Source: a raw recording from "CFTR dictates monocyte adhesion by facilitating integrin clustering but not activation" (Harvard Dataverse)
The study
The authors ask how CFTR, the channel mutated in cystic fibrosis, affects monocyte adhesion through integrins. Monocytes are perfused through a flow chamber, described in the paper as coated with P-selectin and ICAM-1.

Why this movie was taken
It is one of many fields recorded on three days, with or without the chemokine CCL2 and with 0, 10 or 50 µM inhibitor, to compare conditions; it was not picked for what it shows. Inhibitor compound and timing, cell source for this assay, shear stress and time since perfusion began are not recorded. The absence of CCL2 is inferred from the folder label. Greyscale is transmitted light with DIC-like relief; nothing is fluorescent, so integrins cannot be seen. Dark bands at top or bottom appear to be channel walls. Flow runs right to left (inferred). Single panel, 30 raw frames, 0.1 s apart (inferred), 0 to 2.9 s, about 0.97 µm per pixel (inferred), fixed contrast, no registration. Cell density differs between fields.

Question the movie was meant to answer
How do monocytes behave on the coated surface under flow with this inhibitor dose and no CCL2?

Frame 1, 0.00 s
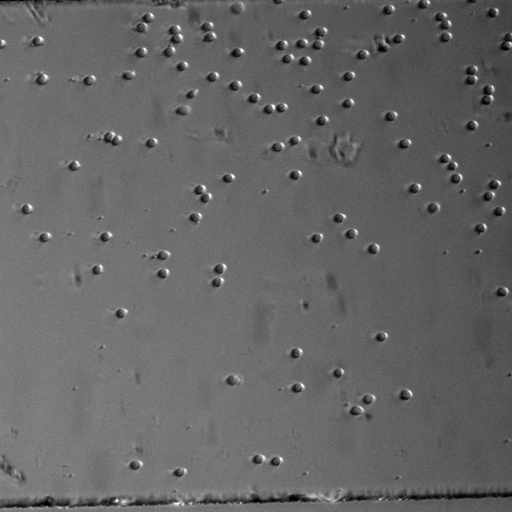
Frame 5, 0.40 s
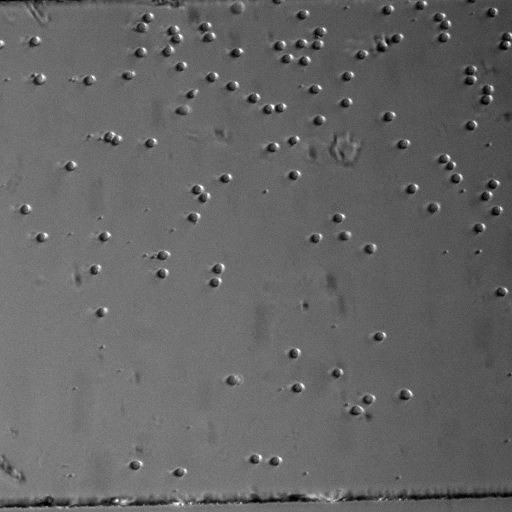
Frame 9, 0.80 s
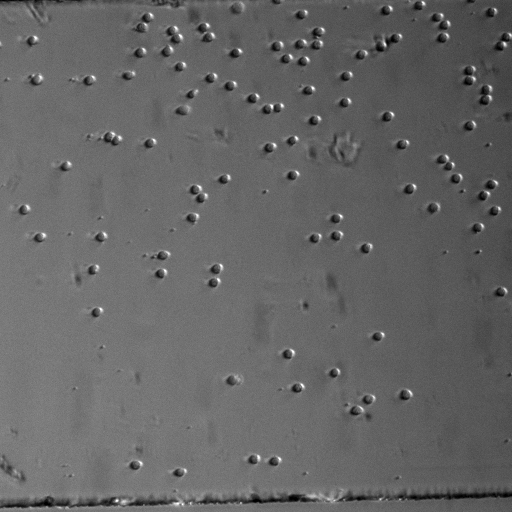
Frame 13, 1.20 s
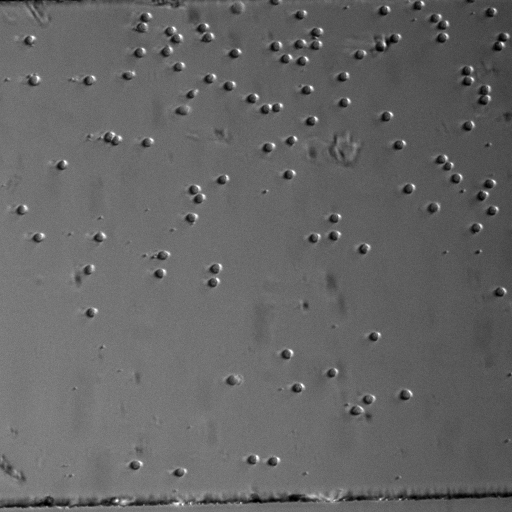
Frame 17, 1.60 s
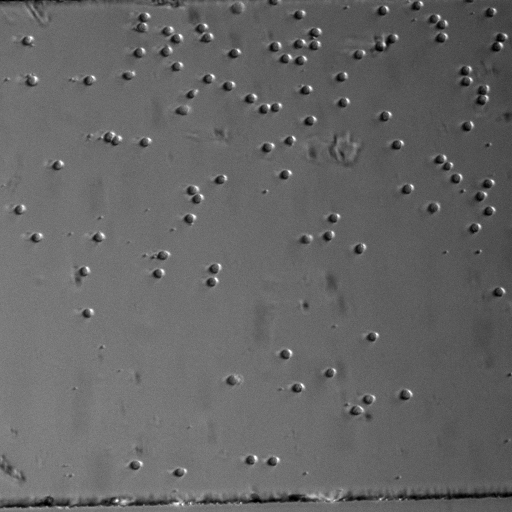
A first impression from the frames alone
Slipping cells move at an intermediate speed, far above rolling but far below free flow. Rollers creep at about 3.6 µm/s and the cell lost at 2.2 s leaves at 1.1 mm/s or more. Slipping cells cover about 3.5-8 µm per 0.1 s (35-80 µm/s), some over two or more frames, as soft single images rather than the ghost-plus-streak of true release. If they were fully free, the whole displacement would take only about 5-15 ms. So a slip may be a sustained, braked state. A cell dragged out on an elongating membrane tether, or hanging on one or two PSGL-1 bonds slightly off the floor, would behave this way. Brief free flights with rapid recapture remain possible, because frames are 0.1 s apart.

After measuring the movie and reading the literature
One slipping immune cell was braked, not free
When rolling immune cells suddenly slip forward, the motion blur of one of nine slips examined shows the cell spread evenly along its path, at less than a tenth of the speed of a released cell, so it was not a single free flight; the others are mixed or unreadable, and slips look like the far end of ordinary jerky rolling.

What is untested comes first: the exposure time is unknown, no tether or bond can be seen, and only one slip carries the strongest statement below.

Monocytes here roll on the coated floor at a median of 3.4 µm/s, and 6 of 71 suddenly slip. The three reported slips are real: 7.8 and 7.4 µm in successive intervals for one cell, 3.4-4.6 µm in three for another, 3.0 and 2.8 µm for a third; a fourth was missed. Only the slipping cell softens, and the field does not move.

The speeds lie between rolling and release, but slips are not shown to be a separate class. The 2,059 steps form one heavy tail, although an exponential tail would predict fewer large steps (2.4 against 8), and those 8 come from five cells. Slips also occur in one further 10 µM field, one 50 µM field and one field without inhibitor, and were not found in two fields whose cells barely roll: 11 of 282 cells in all.

Is a slip braked, or a millisecond flight? The released cell leaves a ghost and a streak in one image, so blur records where a cell spent the exposure. I fitted nine slips as the cell's own sharp image spread over positions, with synthetic controls. One of nine, the first cell in frame 2, is spread evenly along about 9 pixels; one fast hop fits clearly worse, and synthetic hops do not look like it. A released cell would cover at least 130 pixels in the same exposure, so this cell was at least 14-fold slower on average, whatever the exposure lasted. A second cell favours travel over a single hop but lacks matched controls. A third shows a double rim and probably two resting places. One is partial and five are undecided.

Limits. Four short stops 2-3 pixels apart fit the first cell as well as a smooth slide, so 'braked' means slow on average, by drag or by rapid serial catching. Its next frame does not distinguish hop from travel, so a duration beyond one exposure is not shown. Averaged slips show no slow decay. A cell without inhibitor jumped about 20 pixels between two fairly sharp frames, which suggests a fast hop there. Frame averaging during file preparation cannot be ruled out, though the released cell's smooth streak argues against a few averaged frames.

Jumps when tethers break, with load passed to remaining tethers, and rolling at tens of µm/s are already described for neutrophils (PMC4928115; PMC8230032). The source paper could not be read; its record does not mention slips. What is added is modest: a way to read braking from blur, and one monocyte slip that was not a single free flight.

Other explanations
1. Serial short hops with stops: not excluded. Four stops 2-3 px apart fit A as well (rms 3.70-3.71 against 3.60-3.68); three come close (3.76-3.81). About 40% for A.
2. One free flight and recapture: rejected for A in frame 2; disfavoured for B; open for C (hop 3.94-4.29, best 3.86-4.09, even travel 4.14-4.31) and the undecided slips. The no-inhibitor cell covered about 19-22 px between two fairly sharp frames, which favours a fast hop there.
3. Drag on a lengthening membrane tether: fits A's even blur and later slowing, but no tether is resolved and aligned steps are symmetric (before 1.29, peak 2.95, after 1.26 µm, p=1.0, 19 events). About 35% for A.
4. Focus, shake or tracking error: excluded for the named slips.
5. Inhibitor effect: untested beyond these few fields; one no-inhibitor cell slips too.
6. Processing: shutter averaging makes the blur and is the basis of the reading. If the file were made by averaging a few faster frames, steady motion and discrete stops would look alike; the released cell's smooth streak argues against few sub-frames, but file history is unknown. The 3 s excerpt cuts off A's history before frame 1.

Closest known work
PMC4928115 (nearest; opened in passages): mouse neutrophils rolling on P-selectin at about 5 µm/s; breaking a tether gives a forward micro-jump (step 1.7 times the next), and several breaks within about 0.5 s give a very large jump. Same: jumps within slow rolling. Different: neutrophils, labelled tethers seen, no within-exposure timing in the passages read.
PMC8230032 (review, opened in passages): jerky rolling, sudden speed increase of about 2 µm on tether break, load rebalanced on remaining tethers; also rolling at 50-200 µm/s, so this speed range is known.
PMC3656870 (opened in passages): THP-1 monocyte tethers as brakes, by AFM on VCAM-1; no slips in flow in passages read.
PMC8280113 (opened in passages): tethers and slings in leukemic cells on E-selectin; no slip kinetics in passages read.
Left as new: reading braking inside a slip from motion blur, in one monocyte.

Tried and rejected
Against my reading:
- General fast-rise, slow-decay shape: not found; aligned steps symmetric.
- A, frame 3: profile nearly flat (hop 4.32-4.74, best 4.17-4.65, even travel 4.72-4.88), so my earlier statement of steady 85 µm/s for 0.16 s is withdrawn.
- A, frames 1 to 2: x jumps from 118.5 to 115 unseen, so there is dead time or a fast start.
- Field 7 cell 5: moving fraction 0.5 (hop worse by 0.27-0.40, even travel by 0.95-1.33), but the method reads true 0-0.05 as about 0.2 and 0.2 as about 0.4, so the true value may be near 0.2.
- Undecided: D; field 7 cells 1 and 3, and 50 µM cell 16 (flat); main cell 4 (weakly favours travel, 0.75-1.0).
- Two slipping cells of 11 were not fitted (main cell 31, no-inhibitor cell 40).
- Exponential fit to the no-inhibitor cell failed.
Tests needed and not run, because the call budget is spent: independent exposure measurement from consecutive streaks; matched synthetic controls and multi-stop fits for B and field 7 cell 5. Not possible here: fast imaging with a membrane dye.

